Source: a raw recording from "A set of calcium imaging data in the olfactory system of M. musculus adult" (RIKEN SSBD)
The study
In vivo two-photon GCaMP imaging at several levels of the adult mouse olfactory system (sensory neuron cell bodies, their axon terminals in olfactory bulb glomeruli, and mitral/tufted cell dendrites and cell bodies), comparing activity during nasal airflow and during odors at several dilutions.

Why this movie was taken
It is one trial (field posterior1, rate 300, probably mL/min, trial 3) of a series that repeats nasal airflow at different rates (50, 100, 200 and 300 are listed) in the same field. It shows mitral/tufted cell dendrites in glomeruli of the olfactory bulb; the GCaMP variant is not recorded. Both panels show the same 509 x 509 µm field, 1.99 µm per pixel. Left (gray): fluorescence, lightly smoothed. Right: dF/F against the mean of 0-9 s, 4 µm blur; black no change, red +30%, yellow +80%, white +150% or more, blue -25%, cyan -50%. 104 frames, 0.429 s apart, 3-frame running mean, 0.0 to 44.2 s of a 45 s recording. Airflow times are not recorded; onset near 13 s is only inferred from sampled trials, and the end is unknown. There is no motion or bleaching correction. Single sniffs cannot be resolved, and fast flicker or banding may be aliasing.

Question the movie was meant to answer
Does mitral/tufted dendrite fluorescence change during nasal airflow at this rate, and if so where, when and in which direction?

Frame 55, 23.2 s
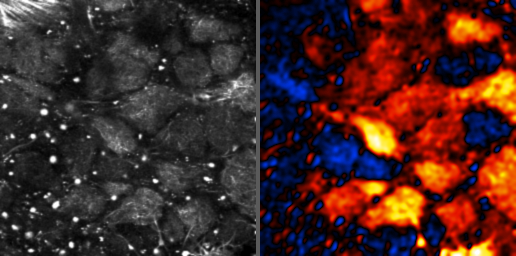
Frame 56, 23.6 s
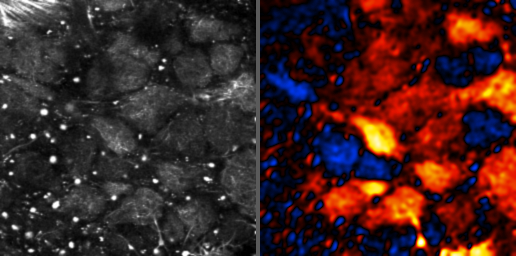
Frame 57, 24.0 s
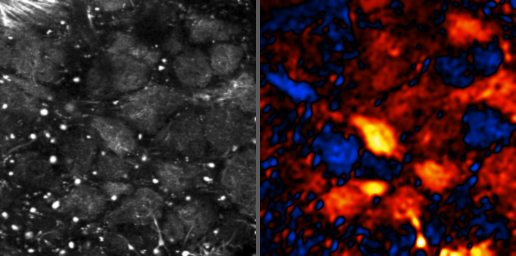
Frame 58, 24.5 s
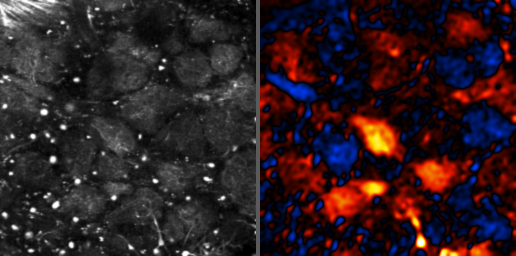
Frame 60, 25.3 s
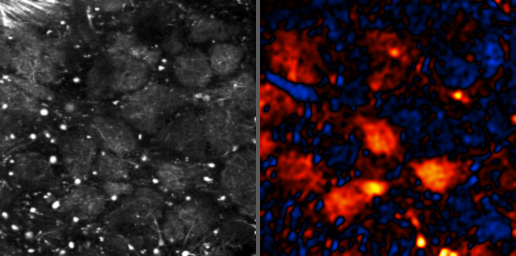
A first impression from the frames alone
One cell fires again with its dendrite while its own glomerulus loses calcium. Seen: from 23.6 to 25.3 s the body climbs to about +145%, and the shaft and its branches stand out within a tuft falling from about +73% toward baseline. Established: sister dendrites share receptor input and are often treated as co-varying. Inference: this cell receives a different input at the end of the drive (disinhibition, offset drive or intrinsic bursting). Averaging a whole glomerulus would hide it. The notes report recurrence at nearly the same time in two other trials.

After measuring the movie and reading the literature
One tufted-like cell brightens as airflow response ends
When the response to air blown through the nose dies away, one nerve cell and its dendrite shaft brighten again for about two seconds while the cluster the dendrite enters goes quiet; this happened in 5 of 5 trials at flow rates of 100 or more and not in the single trial at 50, all in one mouse.

What could not be tested comes first. There is no z-stack to prove which glomerulus the cell belongs to, no measure of inhibition, no stimulus trace, and the source paper could not be read. What follows is one cell in one mouse.

The glomeruli of this field light up when air is driven through the nose at about 13 s, and most fall together at about 23 s. As they fall, a body about 10 µm across below the lower-middle glomerulus, and the shaft running into that tuft, brighten for about two seconds. In the main trial the body goes from +176% to about +320% and the shaft from +118% to +190%, while the tuft drops from +141% to +28%. The late peak comes at frame 57 or 58 in 5 of 5 trials at rates 100-300 and in 0 of 1 trial at 50, where the response had ended long before.

It is not drift, focus or saturation. The running mean and smoothing could blur such an event but not make a rise from a fall. Among 216 compact bright peaks that responded at onset, the only two that rise late in all four trials at 200-300 lie on this body and shaft. It is not the only late rise in the field, however: glomeruli that were not excited at onset, such as the one at upper left, also rise slightly later.

Three corrections. At 200-300 the cell never fell silent, so this is a second calcium peak; only at 100 had it nearly returned to baseline. The branches inside the tuft fall in raw brightness; what rises is their excess over the surrounding tuft, in 5 of 5 trials at 100 or more, four of them not used to draw the mask. And the claim that the cell has its own different input is an inference.

A linear delayed copy of the tuft predicts 36-166% where 159-338% was seen, but a nonlinear lag is not excluded. I favour release from inhibition, at about 55%. The late-rising glomeruli make that plausible. The cell's anti-phase with its tuft at 200-300 (r -0.21 to -0.68) is weak support: it reverses at 100 and 50, and a 3-5 frame lag could produce it.

The nearest paper opened, PMC3578271, already reports odor-offset calcium responses and post-inhibition rebound in cells around glomeruli; PMC6597857 reports timing differences among sister tufted cells. What remains is the airflow case in an onset-responsive cell set against its own tuft. Varying airflow duration, imaging faster and filling the cell would decide.

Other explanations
(1) Separate excitatory offset input: pressure change, return of natural breathing, or drive from the late-rising glomeruli (22%). For: end-locked, and other regions do rise after the end. Against: this tuft shows no rise, and no other onset-responsive compact structure does in 4/4 trials. (2) Lagged copy of the shared tuft input (10%). For: body lags at half-onset by 2 frames (1 in 50_2) and follows tuft ripples by 3-5 frames. Against: a non-negative causal filter fitted up to f54 predicts 108, 166, 115, 123, 36% where 322, 336, 330, 338, 159% were seen; fitting the late peak too gives only 175, 198, 200, 163, 47%. A nonlinear lag (saturating indicator, bursting) is not excluded. (3) The shaft belongs to another glomerulus (10%). For: no z-stack. Against: late-signal map shows a fork inside this tuft without continuation, and held-out branch excess rises in 4 of 4 other trials >=100; the right-hand neighbour is also falling. (4) Focus shift or movement (2%): bright spots stable. (5) Neuropil bleed-through (<1%): wrong sign.
Processing: the 3-frame running mean spreads the event by about one frame each side but cannot create a rise from a fall; light smoothing and the 4 µm blur mix cell with tuft and would weaken the contrast; dF/F scaling and gamma change percentages, not direction. At 2.3 Hz aliasing can shape the ripple and the peak height; a consistent end-locked peak in 5 of 5 trials is not readily aliasing, but only faster imaging would settle it.

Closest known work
Nearest: PMC3578271 (Homma 2013; opened): juxtaglomerular neurons, a class that there includes external tufted cells, with calcium OFF responses to odor offset (3% of responding cells) tracking stimulus duration, and rebound firing in 4/7 odor-inhibited cells. Same: offset-locked calcium rise in a cell near a glomerulus. Differs: odor not airflow; cell type unidentified; passages read show ON, OFF or INHIBITED cells, not ON plus OFF, and no comparison with the cell's own tuft. PMC6597857 (opened): sister superficial tufted cells of one glomerulus differ in timing after one inhalation; not offset after sustained airflow. PMC5890244 (opened): sister M72 mitral/tufted cells show diverse excitation and inhibition; the searched passages showed no post-stimulus burst. PMC8059884 (opened): diverse glutamate drive onto mitral/tufted dendrites. PMC4219419 (opened): tufted cells with fast on/off kinetics. PMC3208311 (Dhawale 2010) and PMC6596515 (Wu 2017, airflow-elicited bulb activity): tried, not available, so airflow offset responses may be reported there. Left as new: an airflow-offset peak in one onset-responsive cell against its falling tuft.

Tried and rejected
Against the reading: branch raw signal falls (only its excess rises); anti-phase during drive held at 200-300 but not at 100 or 50, and a 3-5 frame lag can produce it; body-shaft correlation was -0.36 in 200_2; the event is not the only late rise in the field, since glomeruli unresponsive at onset also rise at f59-66. A spot at the tuft's edge (158, 197) met the loose late criterion in 3 of 4 trials, but at f54, before the event, so it is tuft ripple. Rejected as causes: drift, saturation, focus or movement, linear delayed copy.

